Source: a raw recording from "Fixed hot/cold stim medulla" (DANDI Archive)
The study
The authors image live larval zebrafish by two-photon microscopy while the water flowing past them is warmed and cooled, and ask how neurons of the medulla represent hot and cold stimuli.

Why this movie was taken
It is one of many optical planes, recorded one after another, each during its own run of a similar temperature sequence; it was not chosen for what it shows. The larva is 7 days old, nac -/-, Elavl3-H2B:GCaMP6s: the calcium indicator sits in neuronal nuclei, so each small spot is a nucleus, brighter when its neuron is active. One grey panel, aimed at the medulla but possibly including neighbouring regions; orientation is not given. 171 frames, each a 6.3 s average, 0 to 1068 s; 0.893 µm per pixel. Brief calcium changes are blurred; motion and bleaching are uncorrected, the focus may drift, and fine speckle is photon noise. Approximate water temperature (°C): 24.8 at 0 s; 18.2 at 75 s; 25.6 at 100 s; 24.1 at 133 s; 31.8 at 160 s; 28.8 at 192 s; 34.8 at 221 s; about 32.5 over 247-317 s; about 18 over 411-495 s; 25.4 over 538-625 s; 33.2 at 662 s; 32.2 at 740 s; 25.5 at 802 s; 24.2 at 866 s; about 18 over 918-969 s; 30 over 1004-1017 s; 25.3 at 1049 s; 31.5 at 1068 s.

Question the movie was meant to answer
Does the fluorescence of nuclei in this plane change with water temperature, and if so which nuclei, when and in what way?

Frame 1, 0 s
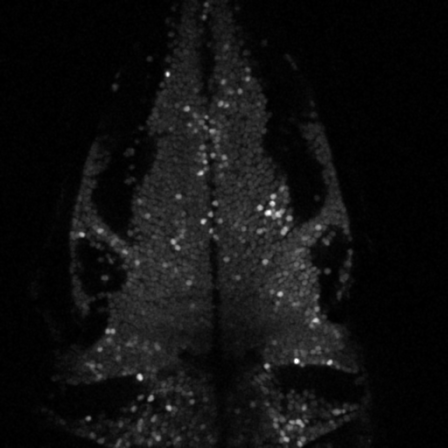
This is the hindbrain of a larval zebrafish, its two halves packed with neuronal nuclei on either side of a dark midline. The tissue tapers at one end, probably toward the spinal cord, and broadens at the other, where separate cell groups are probably cerebellum or neighbouring regions. The dark lateral pockets lack labelled nuclei and are probably neuropil, where axons and dendrites meet.

From other work, trigeminal and spinal sensory neurons detect skin temperature and feed the medulla, whose circuits respond to heating or cooling, some transiently and some persistently, and help adjust swimming. Firing admits calcium, which reaches the nucleus and brightens GCaMP6s, which fades over seconds. The coming swings, about 18 to 35 °C, test which neurons follow heat, cold or change itself.

At about 24.8 °C, most medullary nuclei are uniformly dim, consistent with low activity. A minority stand out: scattered cells along the midline, many in the broad-end groups, and a tight lateral cluster beside the neuropil on one side, without an equally bright partner opposite. That asymmetry could reflect one-sided ongoing activity, or a tilted plane. A single frame cannot separate firing from strong indicator expression, nor assign any of it to temperature.

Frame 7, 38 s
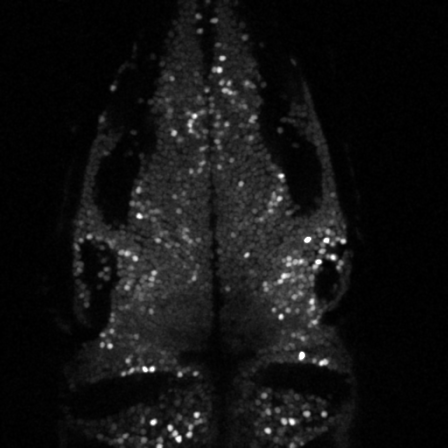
Lateral hindbrain neurons are becoming active together, probably as the water cools from 24.8 °C toward 18.2 °C at 75 s. Over the last 12 s or so, with the anatomy steady, nuclei around the broad-end lateral pocket and in the adjacent medulla brighten progressively, strongest at 38 s. A weaker, similarly placed group rises across the midline, so both halves take part. Cells in the groups at the broad end and near the midline toward the tapering end also brighten.

The gradual build-up over successive frames suggests recruitment or sustained firing, with calcium accumulating in nuclei. Cold-driven sensory input is one explanation; a swim attempt, arousal or spontaneous activity could do the same, and only repeated cooling can separate them.

In the first 19 s the focus shifted to different cells, so the fading of the early lateral cluster need not mean silencing. Bright nuclei now line the opposite neuropil edge too, so its one-sidedness was probably at least partly due to the plane.

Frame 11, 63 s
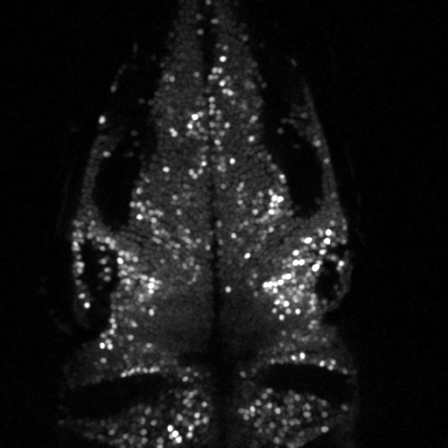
The lateral hindbrain neurons keep building up activity on both sides, and the response spreads through the medulla, probably while the water is still cooling toward 18.2 °C. The stronger lateral group climbs first, clearly by 50 s, and its partner across the midline follows closely. Nuclei along the inner edge of the neuropil then brighten. Mostly between 57 and 63 s, many more join faintly in the medial medulla and in files beside the midline toward the tapering end. The broad-end groups also gain many moderately bright nuclei.

A roughly 25 s climb in matching places on both sides weakens the idea of one brief swim attempt; it suggests sustained drive or repeated bouts, with nuclear calcium summing. Cold input relayed from sensory neurons would fit, with the later cells perhaps downstream or simply less sensitive, but rising arousal remains possible. Some isolated medial nuclei hardly change and most of the medulla stays dim, so this is selective recruitment rather than overall brightening, although slight focus drift may contribute locally.

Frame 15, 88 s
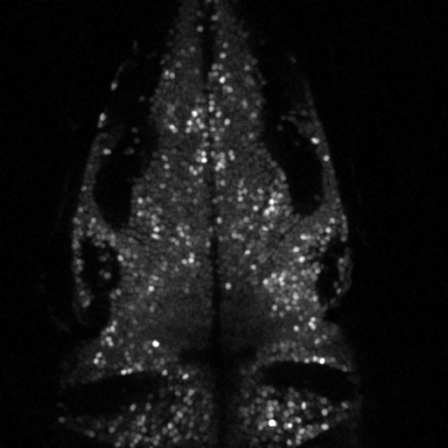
The lateral hindbrain neurons reach their peak near the coldest moment and then lose activity as the water rewarms from 18.2 °C at 75 s toward 25.6 °C at 100 s. Both lateral groups are at their brightest around 69 to 75 s. The weaker one is already fading at 82 s, while its stronger partner holds on and drops steeply by 88 s. Scattered medial medullary nuclei keep joining until 75 to 82 s, then most dim too, though some small groups beside the midline toward the tapering end stay bright.

A peak at the cold trough and a fall on rewarming fit cold-driven input being withdrawn, with calcium clearing from nuclei over seconds, and the later medial cells probably lie downstream or respond more slowly. Ending arousal could look the same. A focus shift probably exaggerates the last drop, since isolated medial nuclei that had been steady also dim by 88 s. The next cooling should decide.

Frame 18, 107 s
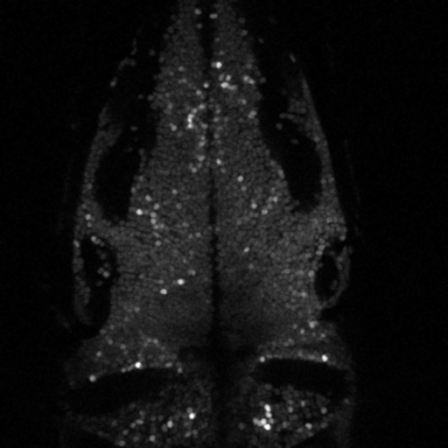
The cold-period activity drains away as the water rewarms to about 25.6 °C, returning most of the medulla to a low, even baseline. Both lateral groups lose most of their remaining signal by 94 s, and scattered medial nuclei thin out with them, so by 107 s only a sparse set of neurons stands out. Cells beside the midline toward the tapering end fade more slowly, and some are still bright. They may keep firing after the cold drive ends, or clear calcium slowly.

The fading continues over several frames, which supports a real fall in activity beyond the suspected focus shift. It fits withdrawal of cold input, though waning arousal is still possible. No broad new population rises, so this rewarming evokes no obvious widespread warm response here.

A compact broad-end cluster instead brightens by 94 s and stays bright, perhaps from local spontaneous activity. The neuropil outline changes by 107 s, so the two newly bright medial nuclei could have drifted into focus.

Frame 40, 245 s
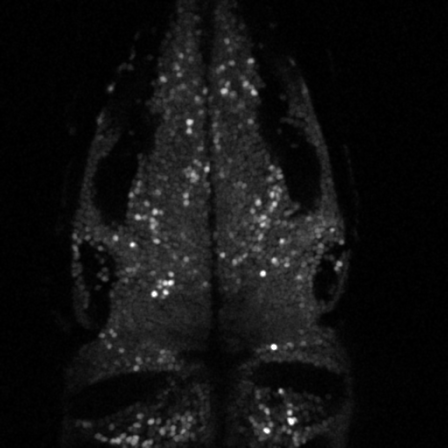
The hindbrain's response to heat is smaller and more local than its response to cold. Each heating recruits a compact cluster on the weaker side, toward the broad end. It brightens as the water passes about 30 °C, at 157 to 170 s, sinks as the water cools toward 29 °C, then climbs steeply from 226 s and is intense by 232 to 245 s. The anatomy at 245 s resembles 195 to 201 s, when the cluster was about half as bright, so this late rise is probably real firing rather than a change of depth.

Neurons beside the neuropil flare at 220 to 226 s, just at and after the peak near 34.8 °C, more strongly on one side, with others around the broad-end pocket and in the medulla. The plane is far displaced then, so cells from another depth probably contribute. By 245 s the inner neuropil edges and small medial clusters remain moderately active near 32.5 °C, from continuing heat drive or slow decay. The lateral cells that dominated the cold trough are close to baseline at 245 s, which suggests that heat and cold use largely separate cells here.

Neurons near the tapering end also flare at 119 to 138 s, before the heating and with the plane displaced, so cells at another depth or local activity are likelier than warmth.

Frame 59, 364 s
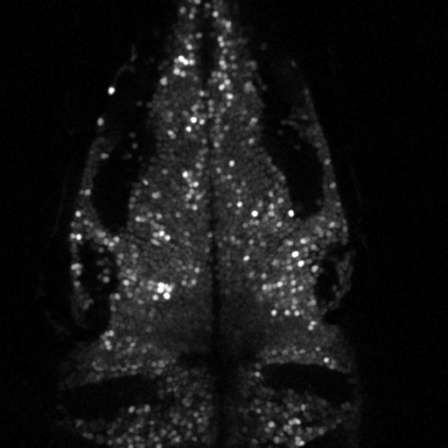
Hindbrain activity shifts from one set of neurons to another as heat gives way to cooling. During the hold near 32.5 °C, neurons along both inner neuropil edges stay moderately active and flare briefly on both sides at about 276 and 308 s, with scattered medial cells joining and falling back within a frame or two. The plane jumps around the same frames, so short swim attempts or other movement are likelier than changes in heat drive. Between flares the activity declines only slightly, so adaptation to heat is not clear.

As the water cools from 317 s toward 18 °C, different cells take over. Lateral neurons beside the broad-end pockets and files beside the midline toward the tapering end begin brightening at about 346 to 352 s, when the water is still 27 to 28 °C. By 364 s, near 25 °C, many neurons around both pockets and others in the medulla are active. The plane drifts slowly meanwhile, so a few may enter by depth. This repeats much of the first cooling's pattern, but begins at temperatures above that cooling's starting point, so falling temperature seems to matter as well as cold itself. Arousal could still contribute.

The compact one-sided cluster stays bright well into the cooling, so its activity does not simply track the current temperature.

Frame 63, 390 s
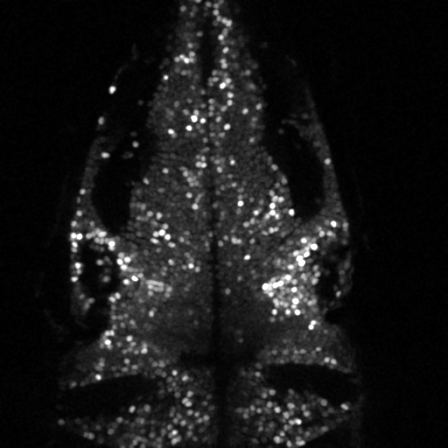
The cooling response now builds in the lateral hindbrain on both sides, more strongly on one, repeating the gradual, uneven recruitment of the first cooling. On the stronger side, a short row of neurons at the group's medial tip lights up by 371 s. A row at roughly its mirror position on the weaker side climbs over the same 364 to 377 s, just lateral to the compact cluster. Activity intensifies through the neighbouring lateral cells on both sides through 390 s, while neurons along the neuropil edge farther toward the tapering end join by 383 to 390 s on the stronger side. Matched rows rising together suggest a shared cold drive reaching paired groups, although arousal remains possible.

The compact cluster on the weaker side does the opposite: it fades after 377 s and is dim by 390 s. Its earlier brightness was therefore probably not fixed strong expression. Because its immediate neighbours are rising at the same time, the fade is not a general silencing of that side, so inhibition from the opposite side is not needed to explain it. A heat-related drive that is slow to end would fit better. Slow focus drift may exaggerate the loss.

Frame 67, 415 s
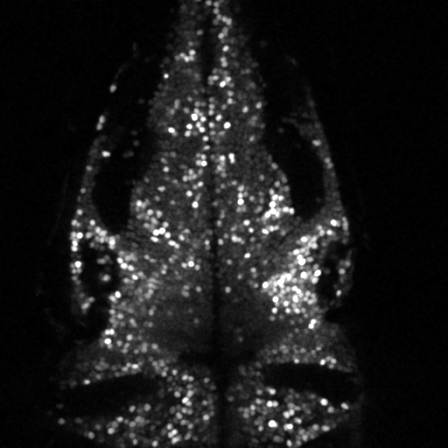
The cooling response spreads from the lateral groups into the medulla as the water reaches about 18 °C. The stronger lateral group stays intensely active, and more neurons around its early medial row fill in, so the row no longer stands out. The weaker side's lateral row and pocket cells have reached a plateau. Neurons along the inner neuropil edge strengthen on both sides, mainly from 402 s on the weaker one. Over the same frames, scattered medial cells and short files beside the midline brighten gradually.

This repeats the lateral-first, medial-later order of the first cooling, which supports medial cells being downstream or slower to accumulate calcium, though arousal could still spread this way. Several isolated medial nuclei stay nearly constant and the medial broad-end region stays dim, so recruitment is selective, although slight focus change may add some cells.

The compact cluster on the weaker side sinks to a low level by about 400 s and does not recover, while the cells just beside it stay bright. Whether the widespread activity lasts through the cold hold should separate cold from cooling responses.

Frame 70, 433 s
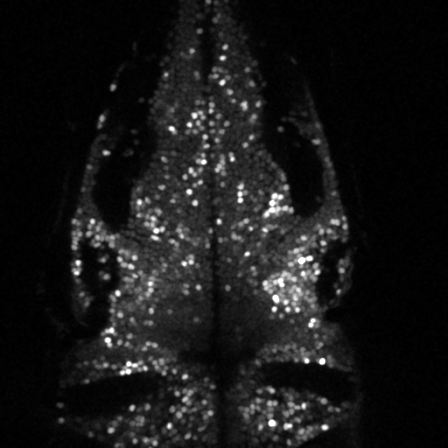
The cooling response is starting to fade although the water stays at about 18 °C, so many of these neurons probably respond mainly to the temperature drop or adapt quickly to steady cold. Files beside the midline toward the tapering end dim slightly by 421 s, then steeply by 427 to 433 s. The stronger lateral group also loses intensity, including its early medial row, and many scattered medial cells weaken. Other neurons hold on: the cluster at the inner neuropil corner on the stronger side and a short medial file beside it stay bright, which suggests tonic cold drive or slower calcium clearance.

This decay without rewarming means the fall after the first cooling need not have been caused by removing the cold. Waning arousal remains possible. A small focus change around 427 s probably exaggerates some losses and may explain the nucleus that appears next to the midline; a row brightening at the broad end on the weaker side shows that the dimming is not uniform.

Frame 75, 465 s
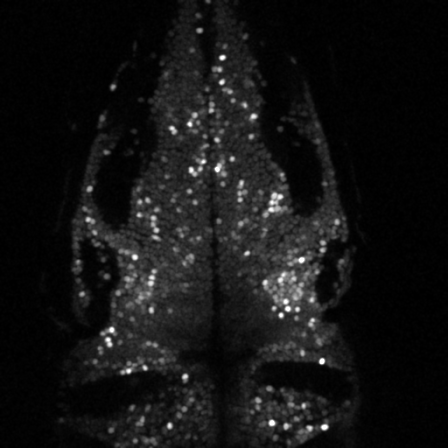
The cold response settles from a widespread burst into a smaller, sustained core while the water stays at about 18 °C. Scattered medial neurons and many cells around both broad-end pockets dim progressively, mostly by 452 s, and the broad-end groups quiet too. On the stronger side, the part of the lateral group beside the pocket fades, but its compact medial part stays active, including a few cells at its broad-end margin that hold or brighten slightly. The inner neuropil-corner cluster, a short file beside it, a file on the weaker side and small groups flanking the midline also persist.

Persistence for another 30 s favours continued firing over slow calcium clearance in this core, probably tonic cold drive, though self-sustaining local activity is possible. The fading cells probably respond to cooling or adapt. Slight focus drift may change individual nuclei, but several unrelated bright nuclei stay steady, so it is unlikely to explain the broad decline. Waning arousal could contribute; rewarming will test whether the core depends on cold.

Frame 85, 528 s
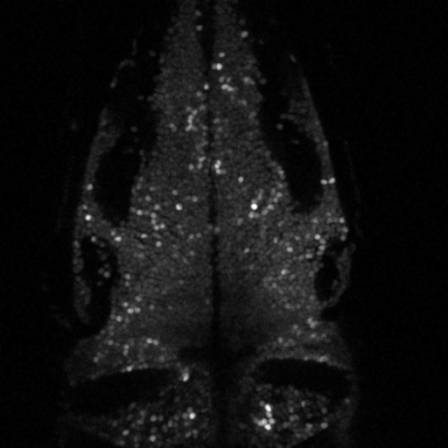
The sustained cold core keeps firing to the end of the cold hold, then shuts down as the water rewarms from about 18 °C toward 25.4 °C. Through 484 to 496 s the stronger lateral group stays bright, especially at its broad-end margin, and part of its weaker partner strengthens. On rewarming the weaker group falls first, losing about half its signal by 509 s. The stronger group reaches half by 515 s, with its short medial row outlasting most neighbours until then, and by 528 s little remains. The inner neuropil-corner cluster and scattered medial neurons fade over the same frames, so one common loss of cold drive could explain them all. The timing supports tonic cold drive over self-sustaining activity, though waning arousal could coincide.

A plane shift developing by 528 s exaggerates the final loss and may supply the bright nucleus near that corner, but most of the decline came earlier, with the anatomy nearly steady.

A few broad-end neurons on the weaker side brighten briefly around 496 to 509 s, and a compact broad-end cluster on the stronger side intensifies at 509 to 521 s, then weakens slightly by 528 s. This recalls the first rewarming, so a warming response is possible there.

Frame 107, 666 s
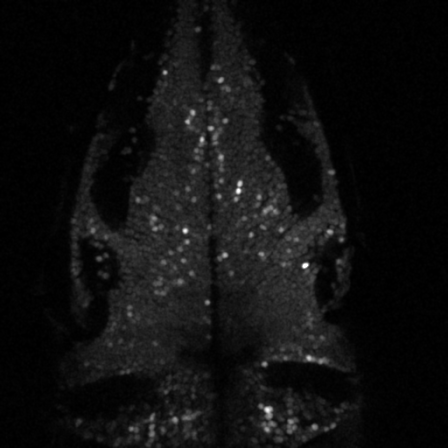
With the cold drive gone and the water steady near 25.4 °C, the lateral groups stay quiet. Neurons flanking the midline toward the tapering end and clusters at both inner neuropil edges are conspicuous at 553 s, then mostly fade by 641 s. A similar tapering-end flare followed the first rewarming, so these cells may respond to warming or to the end of cold. Each flare coincided with a plane displacement, however, so cells from another depth could explain both.

A few cells fire independently of temperature: one beside the stronger-side pocket and two near the broad-end border flare by 597 s, probably spontaneously.

Heating to about 33.2 °C evokes no broad lateral burst yet. Scattered medial neurons and a bright pair near the midline appear by 666 s, but a large plane shift makes their recruitment uncertain. A higher threshold, or slow build-up, would fit the earlier weak response near 31.8 °C.

The compact broad-end cluster dims during the hold and brightens again by 641 s, modestly supporting the warming response suggested earlier.

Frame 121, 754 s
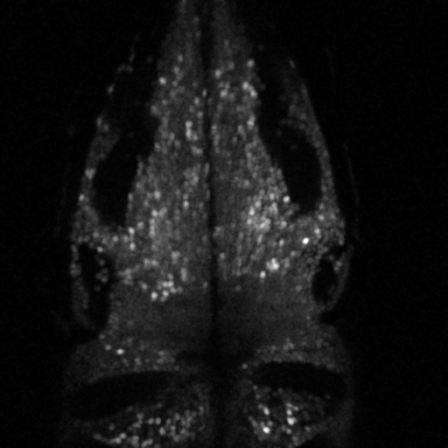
The hindbrain holds a sparse heat-period pattern, then bursts into widespread activity, probably with a swim attempt or struggle. Near 33 to 32 °C, neurons beside the inner neuropil corners stay only weakly active, without the crowding seen near 34.8 °C. This is consistent with a weak or high-threshold heat response there.

The compact cluster on the weaker side builds up from about 680 s and keeps rising through 748 s. From 716 s the plane closely matches 239 to 251 s, when the same cluster was bright at the same temperature; a similar plane near 580 to 610 s, at 25.4 °C, showed it dark. With that comparison, the cluster is probably heat-responsive, and its slow fade during the earlier cooling suggests that it is slow to switch off.

At 754 s, within a single 6 s frame, neurons on both sides light up along the inner neuropil edges, through the medulla and in the outer rims, while the medial broad-end region stays dim and the stronger lateral cold group rises only slightly. Nuclei are smeared along the body axis, so the fish probably moved; smear and displacement obscure individual cells. Cooling has been under way for about 14 s, but this rise is far faster than the earlier cooling recruitment and involves other cells, making motor or arousal activity more likely.

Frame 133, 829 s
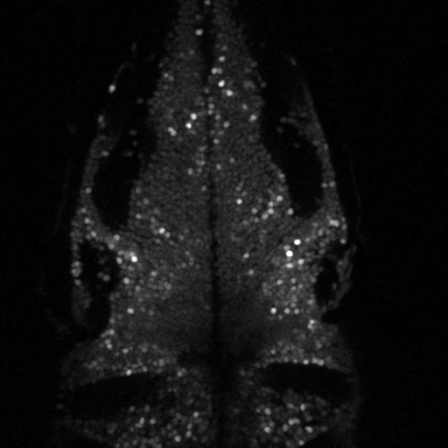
The hindbrain burst ends quickly, and the lateral cold neurons then begin to answer the continuing cooling. Cells along the neuropil edges and in the medulla are close to their earlier level by 766 to 773 s. This brevity supports a swim attempt or arousal over sustained thermal drive.

From about 785 to 792 s, as the water passes 27 °C, cells around both broad-end pockets brighten, more on the stronger side and most clearly at its broad-end margin. They peak near 817 to 823 s, at about 25 °C, well below the level reached at 18 °C. The plane drifts, but at 792 to 804 s it closely matches 358 to 371 s, when these cells also brightened on cooling through 25 °C, so this is probably a real, smaller repeat. The water fell about as far as in the first cooling, but from a warmer start, so the temperature reached matters as well as the size of the drop. The response is already slipping by 829 s, once cooling has nearly stopped.

The compact cluster on the weaker side stays intense through 804 s, near 25.5 °C, weakens by 817 s and is almost indistinguishable by 829 s. This second late fade supports a slow-off heat response, perhaps from persistent local excitation, but the plane changes over the same frames and probably exaggerates the loss.

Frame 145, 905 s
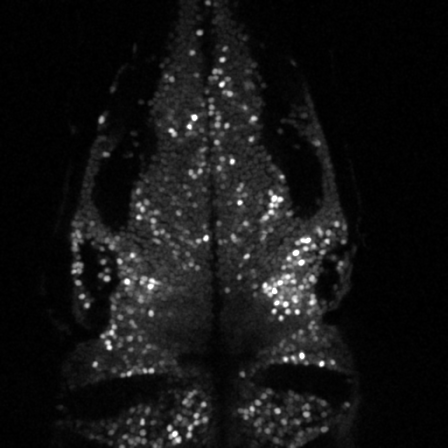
The lateral hindbrain mounts its third strong cooling response, first going quiet and then rebuilding on both sides as the water heads from about 24 °C at 866 s toward 18 °C. The cells that were prominent at 829 s fade by 854 s with the anatomy nearly steady, although the water has become slightly colder. They therefore seem to follow the rate of cooling, not only the temperature. The stronger group begins rising again by 867 to 873 s, within a few seconds of faster cooling, climbs steadily and is intense by 905 s in much the same plane. Inner neuropil-corner neurons and scattered medial cells strengthen mainly from 892 s. Repeating this lateral-first order on separate coolings makes cold-driven input much likelier than coincidental arousal.

The medial-tip row rises together with its pocket-side neighbours, both already clear at 880 s, so neither leads; this weakens my earlier impression of activity starting at the tip. On the weaker side, a small group beside the place of the heat-active compact cluster rises alongside that row, while the cluster's own position stays mostly dim. Heat and cold neurons probably lie side by side there, although the cluster may also be partly out of focus.

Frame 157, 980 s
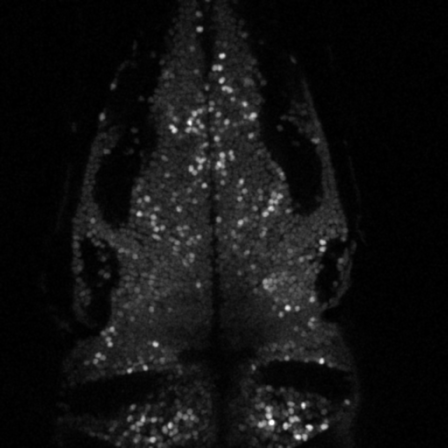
The third strong cold response spreads from the lateral groups through the medulla, contracts to a sustained core, then collapses as rewarming begins. The stronger lateral group peaks at about 917 to 930 s as the water reaches 18 °C, while medial files and inner neuropil-edge cells fill in on both sides. By 942 to 955 s its pocket-side cells and weaker partner fade, but the medial-tip row, some broad-end-margin cells and many medial neurons persist to 967 s. The same split between fading pocket-side cells and a lasting medial core occurred in the second hold, supporting adapting and tonic components of a cold response.

Between 967 and 980 s the core falls sharply with little change in anatomy, so withdrawal of tonic cold drive is likelier than focus drift. Files flanking the midline toward the tapering end, recruited during the cold, start to fade only at 980 s, about a frame later than the core. That lag could be slower calcium clearance or a brief after-discharge, and gives no support for a separate warming response in them. The stronger-side broad-end cells also brighten before rewarming, which weakens the warming interpretation there.

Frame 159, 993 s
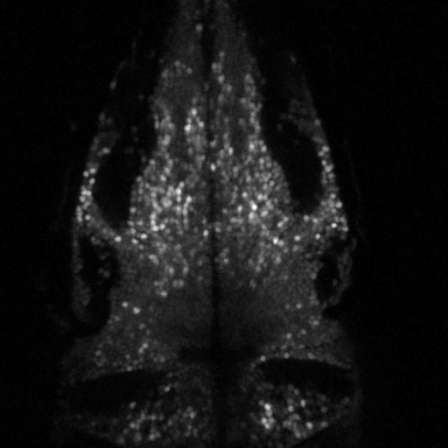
Hindbrain neurons on both sides burst into activity within a single 6 s frame, as the water warms quickly from 18 °C toward 30 °C. At 986 s the cold core is still draining and the lateral cells near the broad-end pocket have dimmed, so the burst is not a continuation of the cold response. By 993 s, cells crowd the medulla in lengthwise columns beside the midline and along the inner neuropil edges, and the outer neuropil rims, quiet at 986 s, join on both sides. The medial broad-end region stays dim and the groups beyond it do not join.

In other work, hindbrain neurons of shared type form such columns, ordered by structure and function (PMC4978520), so whole columns may be recruited together. Recordings at three other depths in this fish show a burst at the same moment of this rewarming, so fast warming out of the cold is probably the trigger, perhaps by provoking a swim attempt or struggle. The burst at 754 s, with a similar pattern, had no consistent counterpart at the other depths and was more probably spontaneous. Smear along the body axis suggests movement, although the tissue also slid about 2 µm after earlier rewarmings without such a burst; the shifted plane exaggerates some gains and losses.

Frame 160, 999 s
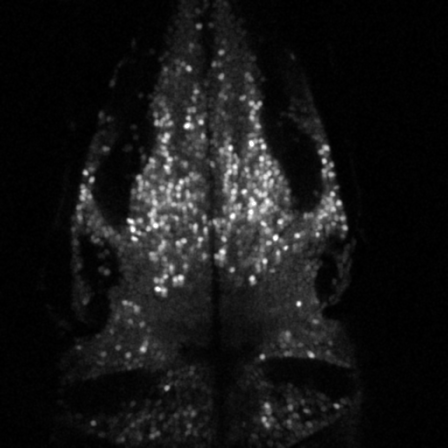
The hindbrain burst deepens rather than ending. Activity extends through both halves of the medulla as the water passes 28 °C on its way to 30 °C. Paramedian columns and neurons along both inner neuropil edges strengthen, and small clusters near the dim medial broad-end region become prominent on both sides. The outer neuropil rims stay active, gaining on the stronger side and slipping slightly on the other, while groups beyond the broad-end border dim, so this is not a uniform gain in brightness.

Another 6 s of growth could reflect continued firing or repeated swim attempts, but nuclear calcium lags firing, so even one brief struggle could produce it. Earlier heating to a similar temperature recruited few cells, so warmth itself is not enough; a rapid climb from 18 °C that provokes a motor or arousal response fits better. Nuclei are less smeared than at 993 s but still drawn out along the body axis, so movement has eased without stopping. The tissue has slid almost 4 µm, its largest displacement in the recording, so refocusing and a changed plane probably exaggerate individual gains and losses.

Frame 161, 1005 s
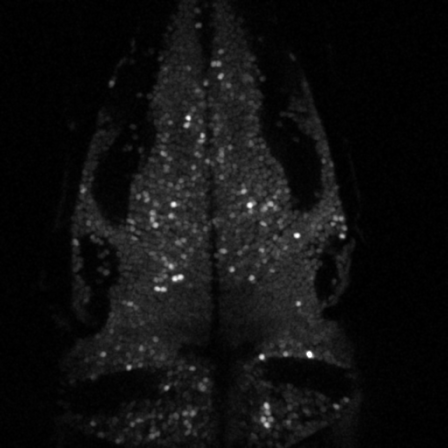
The widespread hindbrain burst ends almost at once, although the water has just reached about 30 °C and is holding there. Within one frame the paramedian columns, the inner neuropil edges and most cells of the outer rims fall to near baseline on both sides. Sustained warmth therefore does not maintain this activity. The brevity resembles 754 to 766 s and fits a swim attempt or arousal; fast warming remains the likely trigger, because the fall comes as the temperature rise levels off.

Nuclear GCaMP6s usually takes several seconds to fade, so so complete a loss is surprisingly fast. Several isolated nuclei and small clusters beside the dim medial broad-end region keep their places, which argues that much of the fall is real, but a change of plane after movement probably exaggerates it. Some of the growth I described at 999 s may likewise have been displacement.

A sparse set stays active, including scattered medial cells on both sides, a paramedian pair, paired cells near the place of the heat-active compact cluster and a compact cluster beyond the broad-end border; these could be warm-responsive or simply independent of the burst.

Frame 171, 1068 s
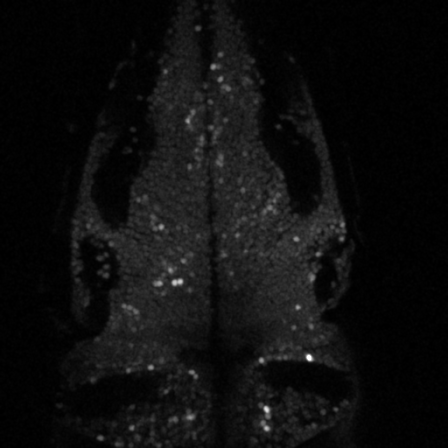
The hindbrain stays in sparse activity through the last cooling and reheating. Medial cells thin further by 1024 s with the anatomy roughly steady, while a few neurons beside the midline beyond the broad-end border flare around 1011 to 1018 s and fade, probably from local activity.

As the water falls from 30 to 25.3 °C, neurons along one inner neuropil edge and a few beside the stronger-side pocket become conspicuous, around 1043 to 1049 s. The lateral cold groups rise only slightly. The cooling is as fast as earlier ones but reaches 25 °C only briefly, and the plane differs from that of the cold periods, so the weak response does not by itself establish a threshold.

Neurons flanking the midline near the tapering end appear by 1037 s as the plane shifts and recede as it returns by 1068 s, strengthening the idea that their earlier flares partly reflected depth.

Reheating to 31.5 °C evokes no burst, but the movie stops 19 s into it, sooner after warming began than the burst at 993 s, so this is no real test of warming rate. Paired cells at the compact heat cluster are bright at 1024 s, weak near 25 °C and bright again by 1068 s, consistent with heat-driven activity, although the intervening plane shift prevents following each cell.

